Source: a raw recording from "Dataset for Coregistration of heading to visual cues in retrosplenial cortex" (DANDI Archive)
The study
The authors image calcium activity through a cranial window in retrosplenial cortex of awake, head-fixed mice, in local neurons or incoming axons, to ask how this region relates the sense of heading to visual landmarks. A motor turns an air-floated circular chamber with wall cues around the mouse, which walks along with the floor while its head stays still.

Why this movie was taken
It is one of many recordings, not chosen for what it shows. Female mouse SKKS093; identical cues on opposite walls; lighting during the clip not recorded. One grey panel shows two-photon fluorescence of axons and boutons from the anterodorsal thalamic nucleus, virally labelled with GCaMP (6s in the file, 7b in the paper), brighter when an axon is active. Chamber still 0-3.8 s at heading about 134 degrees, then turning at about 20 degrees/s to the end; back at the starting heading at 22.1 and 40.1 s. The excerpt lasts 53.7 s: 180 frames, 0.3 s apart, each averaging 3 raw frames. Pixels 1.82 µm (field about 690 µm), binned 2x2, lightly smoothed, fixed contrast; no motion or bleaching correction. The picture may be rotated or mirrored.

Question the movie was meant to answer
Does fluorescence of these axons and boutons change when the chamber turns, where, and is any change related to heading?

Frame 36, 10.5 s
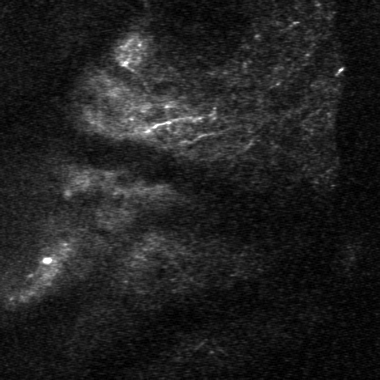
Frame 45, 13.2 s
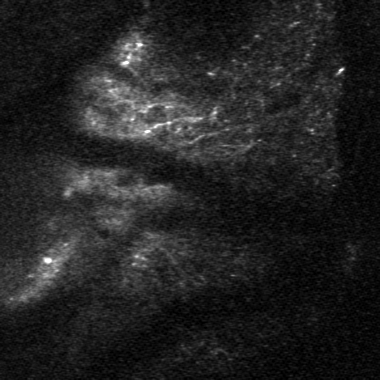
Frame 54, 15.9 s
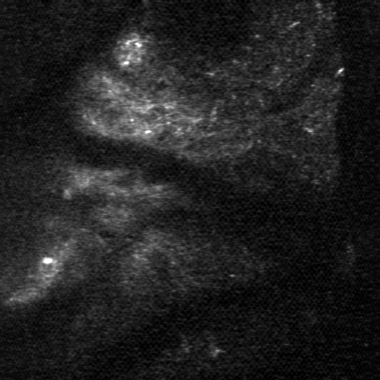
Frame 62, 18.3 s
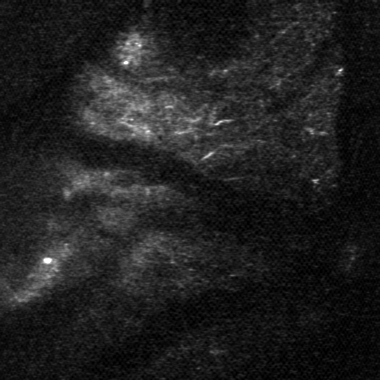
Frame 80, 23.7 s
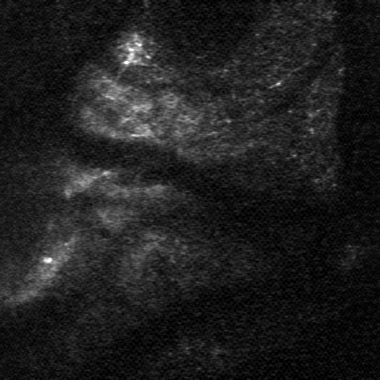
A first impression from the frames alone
One thalamic bouton brightens once per turn over the same broad half of headings, on three passes. Seen: the spot is dim for roughly the first 100 degrees past the starting heading. It is strong at 13.2-16.8 s, 31.5-36.6 s and 47.4-53.7 s, always in the same place, and dims before or near the starting heading. It peaks once per turn although opposite cues look alike. Known: many anterodorsal thalamic cells are head-direction cells. Inference: this bouton carries a heading signal that separates the two matching cue views, even with vestibular input absent. The bright range, near half a turn, is wider than one sharply tuned cell should give at 20 degrees/s. Only three passes exist and many structures were compared by eye.

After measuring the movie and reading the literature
One bouton peaks once per chamber turn
One thalamic nerve ending in mouse cortex brightened once per turn of a chamber whose opposite walls look alike, as the source paper reports for such axons, but in a second recording of the same spot it peaked at about the opposite heading, for reasons one ending cannot settle.

The first reader saw correctly: one compact bouton brightens once per chamber turn, on 3 of 3 passes. Opposite its best heading it falls to about a third. It is 1 of 300 spots with such tuning, and its fit exceeds every best-of-300 surrogate, so choosing it by eye does not explain it. Four backgrounds, no subtraction and a shape fit all agree; shift and a focus proxy do not follow it. A partner spot moves with it, so this is probably one axon. Frame averaging cannot make an 18-s cycle, though binning and clipping may widen the peak.

What could not be tested comes first for the cause. With one turning direction and fewer than three turns per clip, heading cannot be separated from time since the motor started; the peak comes 230 and 185 degrees into the turn in the two clips. Light state is unknown. Most other spots do not repeat with heading at all. A heading signal is still the likeliest reading, because the source paper reports single-peaked ADN axons with paired cues in this very preparation. The main finding is therefore already in the source.

One thing is not in the text I read. File 578 shows the same field and bouton, again peaking once per turn on 3 of 3 passes, but near -176 rather than +3 degrees. A bright branched axon there, active near 0 degrees, lowers the bouton's background-subtracted signal and inflated the match. With it handled three ways, the preferred heading stays between -171 and -178 degrees, though the unsubtracted fit is weak (R2 0.21). So within a clip the bouton distinguishes the two matching views; across recordings its preferred heading is not fixed.

Why is open. A compass settling on the other of two identical cues would do it, as proposed for rat head-direction cells (PMC6124005). The test of that idea went against it: none of the other tuned spots in 578, 14 correlated ones that may be one or few axons, shows a matching reversal, and 500 spots show no common offset. The bouton's brightness at rest heading -8 degrees in 578 hints at a slip during the rest, but that is one event. Drift, a reseated chamber or start-locked activity remain as good or better. I count the reversal as seen in one axon, and its cause as untested.

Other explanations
1. Activity locked to motor start (about 15-20%). For: peaks at about 230 and 185 degrees past start, only 45 degrees apart across the clips; best periods 18.5 and 20.5 s. Against: period near the turn for three cycles.
2. For the between-recording difference: drift or a random re-anchoring, or a reseated or re-zeroed chamber (together most likely). For: the paper reports drift in darkness and random offsets on remapping; no common offset among other spots. Against a pure coordinate change: in 578 the bouton starts at about 1,600 at rest heading -8 degrees, where the later fit predicts 465, then fades at rest. One event.
3. A bright branched axon in 578, active near 0 degrees, faking the reversal through the background ring. Tested: raw spot R2 only 0.21 but preferred -171; frames with low ring, R2 0.52 at -171; template R2 0.47 at -178. It inflates the earlier tuning-curve match but does not make the reversal. The compact spot is visible at 10.5 and 29.7 s and not near 0 degrees.
4. Visual cue response: should peak twice per turn; second harmonic a tenth of the first.
5. Motion, depth, haze, bleaching: disfavoured.
6. Different boutons in the two files: disfavoured; high-pass image r 0.91 after a 1-px shift, shared partner r 0.89 and 0.87.
7. Data handling: averaging 3 frames (0.3 s), 2x2 binning and smoothing cannot make an 18-s cycle but can merge neighbouring boutons and so broaden tuning. Fixed contrast clips peaks. The 53.7-s excerpt limits this to about 2.75 turns, so apparent heading locking and the 180-degree value are both weakly sampled.

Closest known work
PMC10082791 (source, opened): nearest for the main finding, unimodal ADN axons with paired cues; nothing is left as new there.
PMC6124005 (opened): nearest for the side result. Rat retrosplenial and postsubicular head-direction cells with two opposing, including identical, cards: single-peaked within a trial, thought to settle on one of two orientations at entry. Left as new, if real: one thalamic axon in a head-fixed mouse.
PMC9761682 (opened): multi-peaked tuning in symmetric compartments; not a whole-clip reversal.
PMC10060160 (opened) and PMC10932540 (opened): ADN drift and re-anchoring as a population, cues not symmetric.
PMC8496825, PMC9770022 (openings only).

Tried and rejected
Common 180-degree offset: none among 500 spots (mean roll correlations -0.06 to 0.05) nor in offset histograms. In 578, 15 spots have R2 >0.5 in the aligned set; 14 of 15 correlate with each other (r 0.5-0.9), so they may be one or few axons, and those listed prefer -18 to 19 degrees. In 579 those listed are weakly tuned (R2 0.05-0.26), mostly near 75-135 degrees, not 180. Only 2 of 500 spots repeat across passes in both files (r >0.6), the bouton and an edge spot without reversal. Median pass-to-pass r over spots is near zero in all movies (-0.18 to 0.02), and activity patterns in 579 and 578 do not recur at 18 s. Rest-period pattern in 578 matches neither heading template clearly. The 578 surrogate test passes only as a preselected trace (p 0.0055); 578's best spot does not exceed its best-of-300 AR1 95% level (0.67 against 0.69 at 18 s).

